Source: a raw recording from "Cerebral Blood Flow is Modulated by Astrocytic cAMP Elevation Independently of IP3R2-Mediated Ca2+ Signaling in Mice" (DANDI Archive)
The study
Astrocytes wrap the brain's blood vessels. The authors ask whether a rise in astrocyte cAMP changes vessel diameter, and whether that needs calcium release through the IP3 receptor type 2 (IP3R2). bPAC, a bacterial enzyme that makes cAMP under blue light, was expressed in mouse cortical astrocytes by AAV. IP3R2 knockouts, startle and whisker stimulation serve as comparisons.

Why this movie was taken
It is one of many recordings and was not chosen for what it shows. An awake male IP3R2 wild-type mouse, 20 weeks, with bPAC in astrocytes, received 1 s of blue light. Somatosensory cortex is seen from above with a one-photon macroscope; single cells are not resolved. Left: fluorescence of a red astrocyte calcium indicator (brighter as calcium rises); vessels are dark. Right: smoothed brightness change from the first 14 s (mid-grey none, white brighter, black dimmer; ±20%). Blood volume, movement and bleaching also change brightness; neither motion nor bleaching was corrected. Clip 0 to 89.4 s, 150 frames, 0.6 s apart, each averaging 3 raw frames (raw 255-704 of 1600). Blue light 14.2 to 15.2 s; the even flash then is light leaking into the camera. Scale not recorded.

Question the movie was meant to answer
Does astrocyte calcium fluorescence change after the blue-light pulse, and if so when, where and in which direction?

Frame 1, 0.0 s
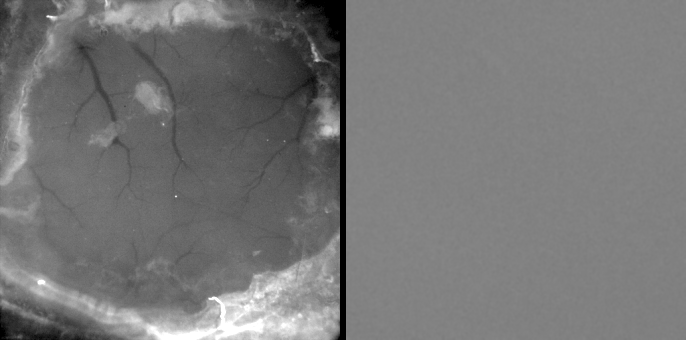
The cortex of an awake mouse is at rest here, before any light-driven cAMP. Its astrocytes carry two proteins: a red calcium indicator, and bPAC, which makes cAMP when blue light reaches it. Astrocytes tile the grey matter, touch synapses with fine processes and wrap vessels with endfeet. When noradrenaline or other transmitters activate their Gq-coupled receptors, IP3 opens IP3R2 channels on the endoplasmic reticulum and calcium enters the cytosol. This wild-type animal keeps that store-release route. The 1 s pulse will therefore ask whether cAMP, normally raised through Gs-coupled receptors, also moves astrocyte calcium, and the wider study asks whether vessel diameter follows.

The indicator glows fairly evenly across the exposed cortex, a pooled signal from many astrocytes and their processes. Pial vessels branch across it as dark lines because haemoglobin absorbs light and blood carries no indicator. Two brighter patches beside the large vessels are probably overlying tissue or uneven expression rather than local calcium activity, since the change map is flat there. That map is near zero everywhere, so this moment matches the pre-light average, which itself includes this frame; it shows no calcium event under way, but cannot give the absolute resting calcium level.

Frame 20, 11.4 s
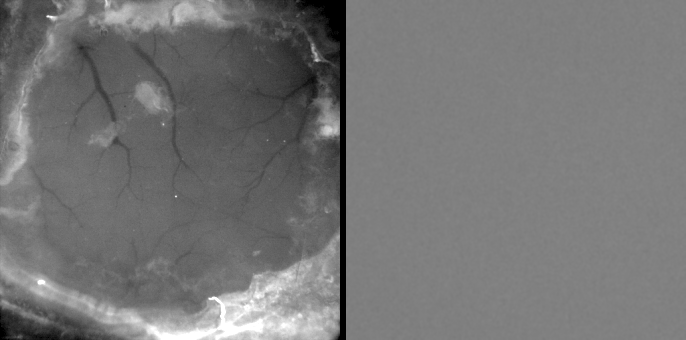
The astrocyte network stays at rest through these 11 s: the calcium indicator's pooled signal holds within about a percent of its pre-light average, with no region of cortex rising or falling in a sustained way. In other awake-mouse recordings, locomotion drives widespread, synchronised astrocyte calcium rises that depend strongly on IP3R2, probably through noradrenaline [PMC12293227]. Nothing like that appears here, so the mouse probably had no strong arousal burst. Individual astrocytes may still be producing small calcium events in their fine processes, but these would average out at this resolution.

The pial vessels keep the same course with no obvious change in width, but they are not perfectly still: the two large vessels turn very faintly darker than their surroundings, by about 0.3%, around 2.4-4.8 s and then recover. Slow vasomotion or a slight shift in brain position could do this, so small vessel-linked fluctuations exist before any blue light. Bleaching is evidently slight over this span. The blue light is less than 3 s away, and a later change well beyond these fluctuations would stand out clearly.

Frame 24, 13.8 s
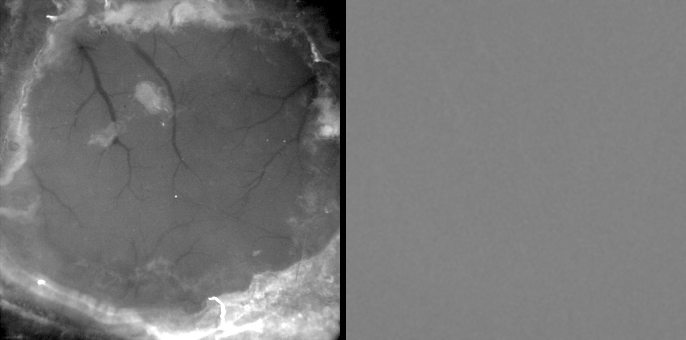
The astrocytes stay at rest in these last seconds before the blue light: their pooled calcium signal remains within about a percent of the pre-light average, and the pial vessels keep their course with no obvious change in width. bPAC makes little cAMP in the dark, but in neurons even that is enough to raise resting activity of the cAMP-dependent kinase PKA [PMC8522238]. Astrocyte cAMP may therefore already sit slightly above its natural level before the pulse; nothing here measures it.

At 13.8 s the change map is very slightly lighter across the whole field, with a barely perceptible trace along the large vessels. This is about the size of the earlier fluctuation, and it appears in one frame only, so it does not count as a calcium rise. A small shift in blood volume or brain position could cause it, as could the first leaked light if this frame's averaging window reaches the pulse onset. The baseline therefore shows no calcium trend leading into the pulse.

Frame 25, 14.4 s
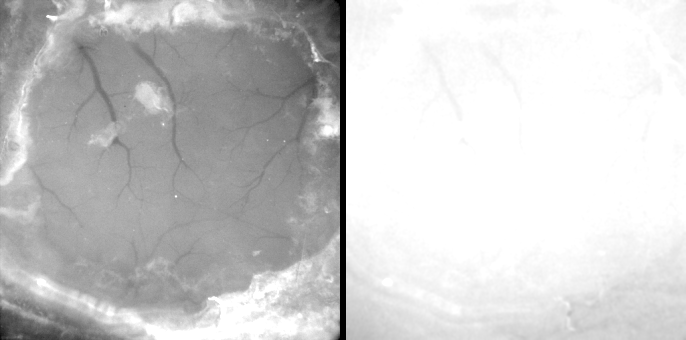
The astrocytes are now receiving the blue light, and bPAC should be starting to make cAMP from ATP. In other work, light absorbed by its flavin-binding domain activates the attached cyclase, which stays active for seconds after the light ends, so a 1 s pulse can keep raising cAMP beyond the flash. Neither cAMP nor bPAC activity is measured here.

The abrupt brightening, beyond the 20% limit of the map over nearly the whole cortex, is not evidence of a calcium rise: it coincides with the pulse and matches the expected light leaking into the camera. The large vessels brighten slightly less, probably because haemoglobin absorbs much of the added light, and they keep their course with no obvious change in width.

Any true calcium change is hidden until the light goes off. Some red calcium indicators also brighten directly under blue light, so a brief afterglow would need caution too.

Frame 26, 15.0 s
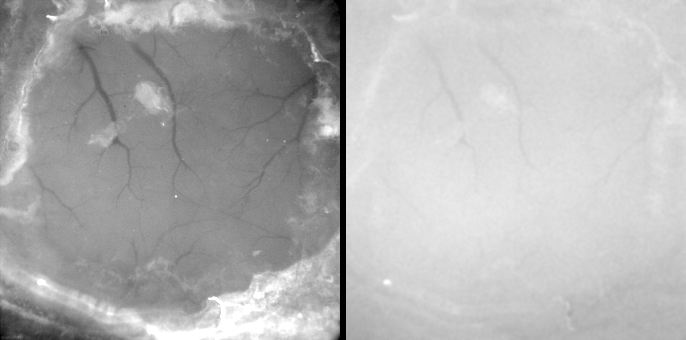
The astrocytes are at the end of the light pulse, with bPAC probably still making cAMP; its product should now be building up in the cytosol, although nothing here reports it. Calcium cannot yet be read, because brightness is still about 13-15% above the pre-light average over most of the cortex, down from beyond the map's limit at 14.4 s.

That partial fall fits the pulse ending at 15.2 s, within this frame's averaging window, so that only part of the window is lit. The pattern also favours leaked light over calcium: the excess is broad, extends onto the tissue bordering the cortex, is slightly stronger on the bright patch beside a large vessel, and is weaker along the blood-filled vessels, as in the flash. A small, early calcium rise or direct blue-light effect on the indicator could be hidden within it. The pial vessels show no obvious change in width, so no vascular response is evident yet.

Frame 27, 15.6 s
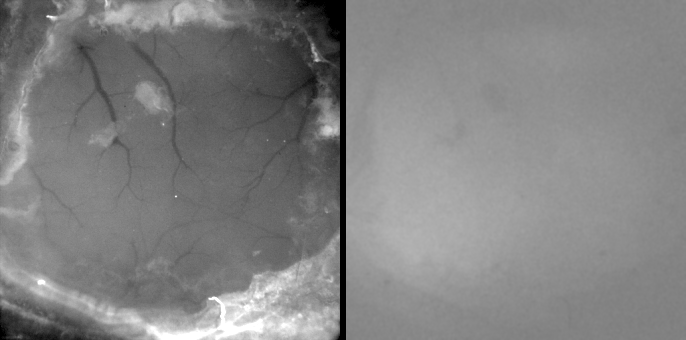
The astrocytes now carry a small excess of indicator signal in the dark after the pulse, the first brightness since the flash that could report calcium. With the leaked light gone, the change map falls but does not return to baseline: roughly 5-6% remains over the cortex on one side of the large vessels and toward the lower window edge, with about 1-3% elsewhere.

The distribution differs from the flash. The excess follows the exposed cortex and fades at its border, and the bright patches beside the large vessels, highlighted during the flash, are now slightly darker than their surroundings. That fits a signal from indicator-bearing tissue, perhaps strongest where bPAC expression or blue light is greatest.

An early cAMP-linked calcium rise is possible, but so is a direct blue-light effect on the indicator; in purified R-GECO1 such effects relax within about a second [PMC3586699]. A knockout mouse of the same study shows a nearly equal excess at this moment, about 3% averaged over cortex against 4% here, so this brightness alone does not show release through IP3R2. The pial vessels show no obvious change in width.

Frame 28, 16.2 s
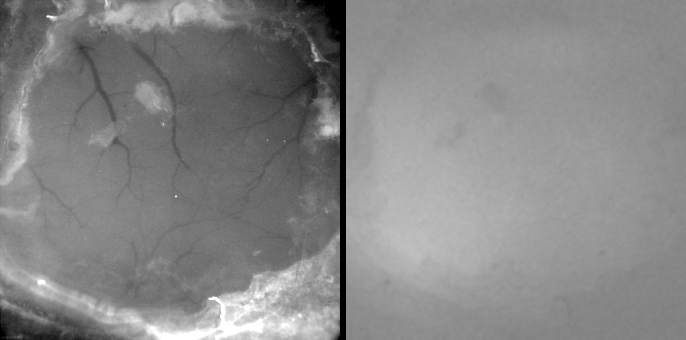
The astrocytes' calcium indicator signal is now growing in the dark, about a second after the blue light ended, so astrocyte calcium is probably rising. The excess has climbed from roughly 5-6% to 7-8% in the strongest region, on one side of the large vessels toward the lower window edge, and to about 3.5-5.5% over much of the remaining cortex. A blue-light effect that simply brightens the indicator and fades would have shrunk, so this growth weakens that explanation. It does not remove it, because calcium-loaded R-GECO1 dims under blue light and recovers within about a second [PMC3586699]. Over the same 0.6 s the excess in a knockout mouse of the study did not grow, which favours calcium release here.

The rise follows the exposed cortex, while the patches beside the large vessels lag and stand out darker, as expected if they carry little responding indicator. cAMP could promote store release by acting through PKA or Epac on IP3 production or IP3R2, but this is a guess: in olfactory bulb astrocytes, β receptors raise cAMP without calcium [PMC13355343]. Arousal from seeing the flash, with noradrenaline release, could also produce a broad rise. The pial vessels show no obvious narrowing, so reduced blood absorption is a less likely main cause.

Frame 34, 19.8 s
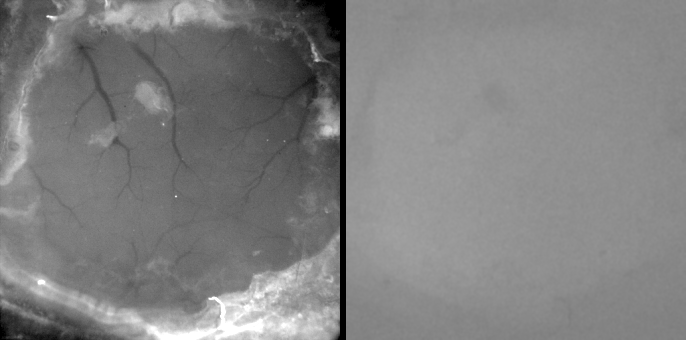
The astrocytes' calcium signal peaks at 16.2 s, eases slowly for about 3 s and then drops, so the response so far is a brief rise rather than a sustained plateau. In the strongest region the excess slides from about 8% to 6% by 19.2 s while the far side barely changes, at about 3.5%. Within the next 0.6 s it falls to about 4% in the strongest region and 2-3% elsewhere, roughly a third of the remaining excess, so the regional difference shrinks.

Astrocytes are probably clearing calcium from the cytosol, with SERCA pumps refilling the endoplasmic reticulum and plasma-membrane pumps exporting the rest, while release weakens. cAMP may still be raised, but it is not measured here. A direct blue-light effect on the indicator could contribute early.

Blood probably shapes the timing too. The large vessels are faintly dark at 17.4-18.0 s, turn faintly bright at 18.6-19.2 s as the cortex briefly brightens by about 0.5%, and lose part of that brightness in the drop. Slight vessel constriction followed by refilling fits, as does a small movement, so the late shoulder and part of the sudden fall need not be calcium.

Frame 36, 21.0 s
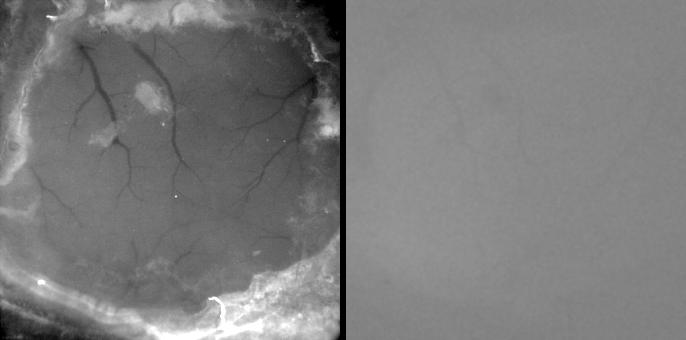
The astrocytes' calcium signal keeps falling toward its pre-light level. The excess drops from about 3% to roughly 2% on the side that responded most, and to about 1% or less across the far side of the cortex. The patches beside the large vessels now stand out less from their surroundings, as expected if the responding tissue is losing its excess and the patches never gained much. Calcium clearance is probably outpacing release, even though cAMP may outlast the pulse.

At 21.0 s the large pial vessels become faintly darker along their courses, with a weaker trace along the branches on the far side. No clear bright edge accompanies the dark lines, so a slight increase in vessel width or blood content is plausible, but a small movement could also do this and the trace is seen in only one frame. If blood volume is rising, haemoglobin absorption would also dim the cortex, so part of this fall may not be calcium.

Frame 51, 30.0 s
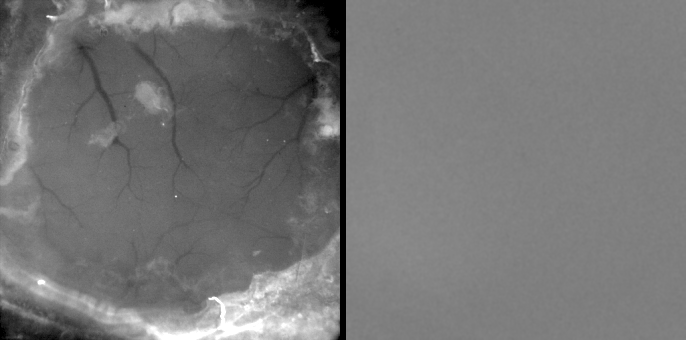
The astrocytes' calcium signal is back near its pre-light level by 30.0 s, about 15 s after the pulse, but the return is not smooth. On the side that responded most, the excess rises again from about 2.5% to just over 3% at 21.6-22.2 s, eases to about 2% by 23.4-25.2 s, climbs to about 3% between 26.4 and 28.8 s, and then drops to within a percent of baseline by 30.0 s. The rest of the cortex follows at lower amplitude.

The large pial vessels help to separate these two rebounds. They are darkest at 21.6 s and still faintly dark to about 23.4 s, so less blood does not readily explain the first rebound; a small calcium fluctuation is possible. The dark traces then fade, so that slight change was not a lasting dilation. At 28.2-28.8 s the same vessels are faintly brighter than before the light, which suggests a brief narrowing, less blood, or a slight movement. Less haemoglobin absorption would also brighten the cortex, so the second rebound may be partly or wholly vascular, although it had begun by 26.4 s, before the vessel traces were clear.

The calcium response therefore looks transient; if cAMP is still raised, it is not holding calcium up.

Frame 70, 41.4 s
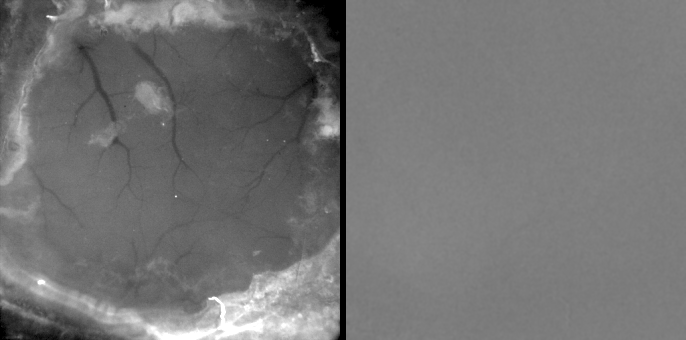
The astrocytes stay close to their pre-light calcium level for the next 11 s, with no second release large enough to separate from background fluctuation. The indicator excess drifts up to about 1-2% around 31.8-36.0 s, mainly on the side that responded most, then falls to about 1% or less there by 37.8 s and stays low through 41.4 s. The rest of the cortex remains near baseline.

These small drifts sit where the early response was strongest, so residual astrocyte activity there is possible. Slow changes in blood volume could produce the same few percent, however, and the earlier rebound has the same ambiguity. The pial vessels show no obvious lasting change in width, with only a faint dark trace along one large vessel at 31.8 s.

Astrocytes have probably restored the balance between calcium release and clearance. The signal does not settle below baseline either, so there is no sign of a delayed calcium decrease so far, although uncorrected bleaching makes sub-percent differences unreadable.

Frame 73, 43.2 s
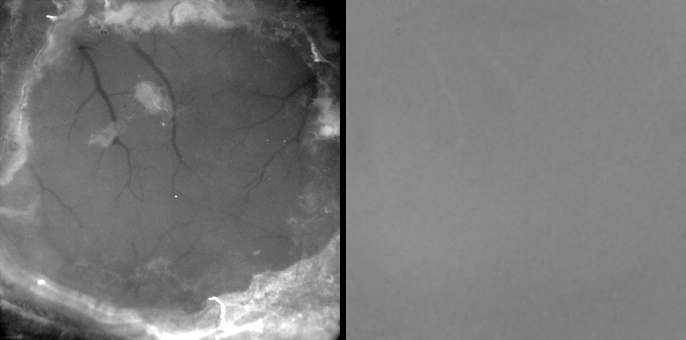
The cortex brightens slightly again, about 28 s after the pulse, and the pial vessels probably contribute, so this is weak evidence for new astrocyte calcium release. Between 42.6 and 43.2 s the indicator excess grows from about 1% or less to roughly 2% on the side that responded most, with a smaller rise over the rest of the cortex. In the same frames the two large vessels become faintly brighter along their courses than before the light.

Blood carries no indicator, so brightening along the vessels suggests slight narrowing, less blood or a small movement, although calcium in overlying astrocytes could add to it. Less haemoglobin absorption would brighten the surrounding tissue too. The same pairing accompanied the rebound at 28.8 s, which makes a recurring vascular or movement-linked fluctuation plausible. A small calcium rise, perhaps with arousal, could still be mixed in; its onset alongside the vessel change does not separate the two.

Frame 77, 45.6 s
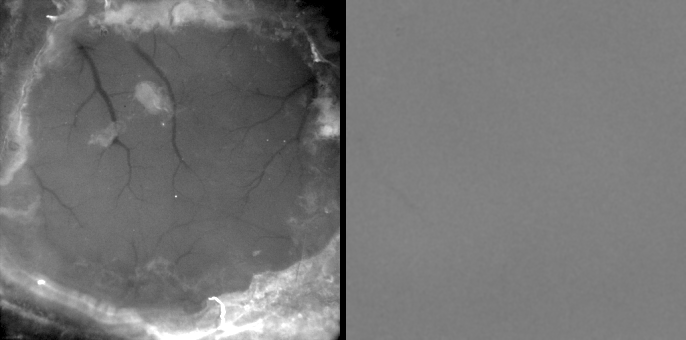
The small brightening at 43.2 s does not develop into a calcium event: within about 2 s, the astrocytes' indicator signal eases from roughly 2% to near the pre-light level, on the side that responded most as elsewhere. The faint bright traces along the two large pial vessels persist at 43.8 s and are almost gone by 44.4 s, while the cortex dims over the same few frames. This shared fall supports a brief change in blood content or brain position as at least part of the rise, although a small calcium fluctuation that decayed at the same time cannot be excluded.

A smaller vessel near the window edge, on the more responsive side, shows a faint dark trace by 45.6 s, already beginning around 43.2-43.8 s while the large vessels were bright. Slight filling or widening could cause it, as could a small local movement, and the large vessels do not clearly share it. It is therefore not evidence of a general dilation.

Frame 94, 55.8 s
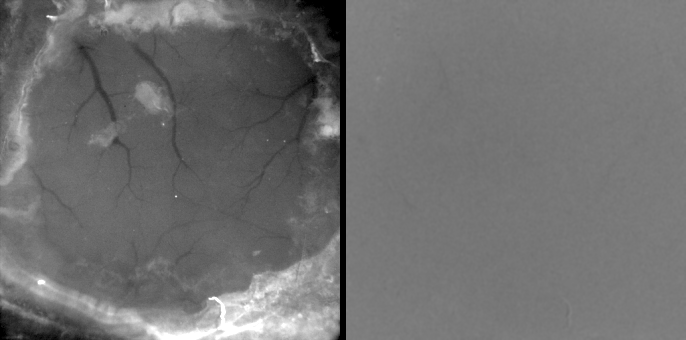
The pial vessels drive the main change in this interval, with no clear second calcium release. The cortex is about 0.6% below its pre-light level at 47.4 s and recovers to within 1% above it by 50.4-52.8 s, by about the same amount on both sides of the window rather than mainly on the side that responded most. At 51.6-52.8 s both large vessels, and more weakly the branches on the far side, become brighter than their surroundings by about 0.5-1%, the clearest such trace so far. Most of this is gone by 54.0 s.

Vessels running in different directions brighten together without clear paired dark edges, so reduced blood content or slight narrowing fits better than sideways shift alone. Some movement is also present, because the brain shifts slightly around 51.6 s and paired light and dark edges appear on the bordering tissue; a focus change could contribute. Recurrence after 28.8 and 43.2 s suggests spontaneous vasomotion or behaviour-linked fluctuation rather than a response timed to the light.

By 55.8 s the cortex is roughly 1.5% below baseline, after faint dark vessel traces at 54.6-55.2 s. Returning blood or bleaching could explain this, so it is not good evidence of an astrocyte calcium decrease.

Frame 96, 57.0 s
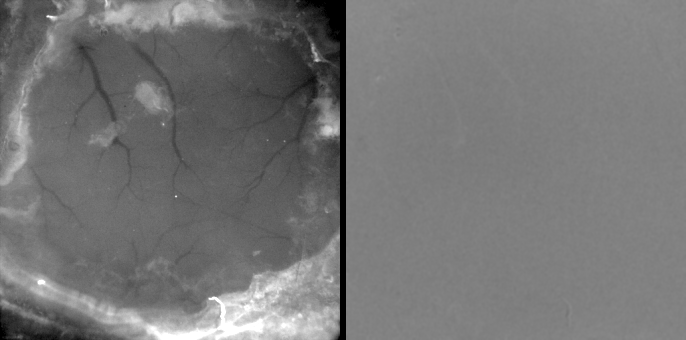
The pial vessels again change together with the cortex, so blood content or brain position probably drives this small fluctuation rather than astrocyte calcium. The indicator signal recovers from about 1% below its pre-light average at 55.8 s to near that average by 57.0 s, with most of the step in the last 0.6 s. Over that step, the faint dark trace along a large vessel gives way to faint bright traces along both large vessels, as expected if they briefly hold less blood or narrow slightly, or if the brain shifts.

The brightening is broad, extends onto the bordering tissue and is not concentrated on the side that responded most after the pulse, which argues against a second release there. The recovery also weakens bleaching as an explanation for the dip at 55.8 s, because bleaching would not reverse in about a second. Astrocyte calcium probably remains near rest, about 42 s after the light.

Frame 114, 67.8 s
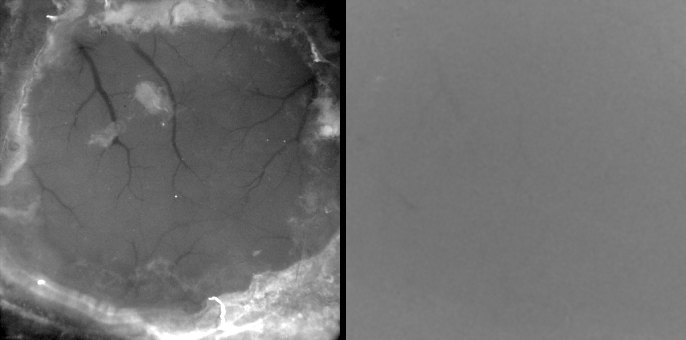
The astrocytes show no second calcium rise between 57.0 and 67.8 s. Their indicator signal wavers between about 0.1 and 1% below its pre-light average until 67.2 s and then drops to about 1.6% below it at 67.8 s, with the side that responded most after the pulse slightly lower still. A small fall in resting calcium is possible, but bleaching could produce the slow part of this decline.

Blood probably explains much of the rest. The first large vessel is faintly dark at 63.6-64.2 s, then the second large vessel and the far branches turn faintly bright at about 65.4-66.6 s, and the first vessel is dark again at 67.8 s, just as the cortex dims. The vessels therefore fluctuate over a few seconds and do not dilate together in a sustained way; returning blood fits the final drop better than bleaching, which would not act so fast. The smaller vessel near the window edge behaves differently: its faint dark trace persists through the interval, so slight lasting filling or widening is plausible there, as is a small lasting local shift. More than 50 s after the light, nothing here clearly links these changes to cAMP.

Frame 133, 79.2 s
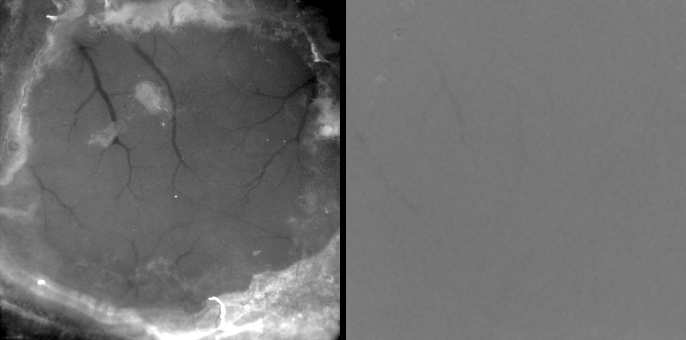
The astrocytes still show no second calcium rise: their indicator signal fluctuates between about 0.6 and 1.8% below the pre-light average, without a sustained step on the side that responded most after the pulse. By the end of the interval the far side and the bordering tissue are almost as far below their own pre-light level, so bleaching, or another field-wide change in brightness, explains this deficit better than a fall in resting astrocyte calcium.

The pial vessels account for the clearest local changes. Both large vessels, and more weakly the far branches, are faintly bright at 69.0 s and again at about 73.2-75.6 s. The first large vessel then turns dark from about 76.8 s and stays so, with its downstream branch, to 79.2 s, while the second is faintly dark at most. The smaller vessel near the window edge keeps the dark trace it already had. Slow changes in filling or width, perhaps spontaneous vasomotion, could do this, as could a small brain shift. About 64 s after the light, these reversing changes in the large vessels give no clear sign of a sustained cAMP-driven vascular response.

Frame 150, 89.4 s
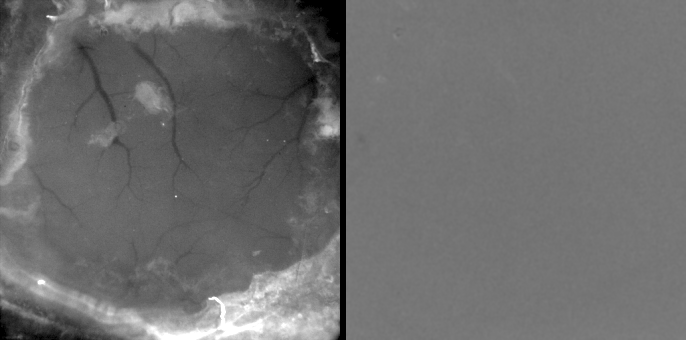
The astrocytes end the clip with no second calcium rise, 74 s after the light: their indicator signal stays about 1-2% below the pre-light average, flickering slightly, with no regional step. The bright tissue and material bordering the cortex are down by about 1-1.4% as well, so most of this late deficit is field-wide, as bleaching or a fall in illumination would be, and little is left to attribute to astrocyte calcium.

The first large vessel is darkest at 79.8 s and its trace is gone by about 81 s. Both large vessels are faintly bright near 83.4 s, the first is dark again at 87.6-88.8 s, and it clears by 89.4 s. The cortex brightens or dims slightly with these swings, which suggests that blood content or small brain shifts drive much of the flicker. Such reversals fit spontaneous vasomotion, not a sustained dilation.

Over the whole clip, the clearest candidate calcium response is therefore the brief, broad rise within seconds of the pulse, strongest on one side of the large vessels. It probably reflects astrocyte release, but this recording alone cannot assign it to cAMP or IP3R2.

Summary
Cortical astrocytes hold releasable calcium in the endoplasmic reticulum, opened by IP3R2 when Gq-coupled receptors generate IP3. Here blue light also makes bPAC produce cAMP, which is not measured. The pooled astrocyte signal stayed within about a percent of baseline until 13.8 s. Leaked light hid calcium at 14.4 and 15.0 s. In the dark, the indicator excess was 5-6% at 15.6 s in the strongest region, on one side of the large vessels, then 7-8% at 16.2 s, with about 3.5-5.5% over much of the remaining cortex. It eased to about 6% in that region by 19.2 s, dropped to 4% within the next 0.6 s, and was near baseline by 30.0 s after small rebounds. Clearance by SERCA and plasma-membrane pumps probably contributes to the fall, but the sudden drop followed a brief brightening of the vessels, so blood may share in it. Later changes of 1-2% often accompanied vessel traces, and the signal ended 1-2% below baseline, as did the bordering tissue. The large pial vessels showed no sustained change; one small vessel kept a faint dark trace from about 43 s.

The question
Partly answered. Indicator fluorescence increases after the pulse: it is above baseline at 15.6 s, peaks at 16.2 s, drops clearly by 19.8 s and is near baseline by 30.0 s. The rise covers most of the exposed cortex and is strongest on one side of the large vessels, toward the lower window edge. Growth in the dark favours a calcium rise over leaked light or a simply decaying indicator artefact, but its true onset is masked at 14.4-15.0 s. A second light trial in this mouse repeated the rise, reaching about 10% averaged over cortex, with the same strong side. In one knockout recording the excess was about 3% at 15.6 s and did not grow, so the growth, but not all the early brightness, may need IP3R2; one animal cannot establish this. The late 1-2% deficit is largely shared by the border and does not show a calcium decrease. cAMP and visually evoked arousal are not separated, although a startle session in this mouse showed no cortex-wide change above about 0.6%; its startle times are not stored.

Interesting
1. The early rise was regionally uneven. bPAC or indicator expression, light delivery or astrocyte responsiveness could differ. The pattern is fairly certain and recurred in the mouse's second trial; its cause is not known. Mapping expression afterwards and moving the light spot would test this.

2. The signal dropped within about 5 s of the pulse, although in neurons currents driven by bPAC-made cAMP decay with a half-time of about 10 s [PMC8522238]. Calcium may follow the onset of cAMP, or release may desensitise or stores partly empty. This is a guess, since arousal, blood or an indicator artefact could also be brief, and the knockout recording dropped at the same moment. Simultaneous cAMP and calcium imaging, paired pulses and indicator-only controls would test it.

3. Large vessels brightened with the cortex at 28.8, 43.2 and 52.2 s, and weak vessel traces also appeared before the light. Spontaneous vasomotion or behaviour-linked blood changes are plausible, with moderate confidence; movement remains an alternative, especially at 52.2 s. Motion correction, a labelled-plasma channel for diameter, and pupil and locomotion tracking across light and no-light trials would separate them.

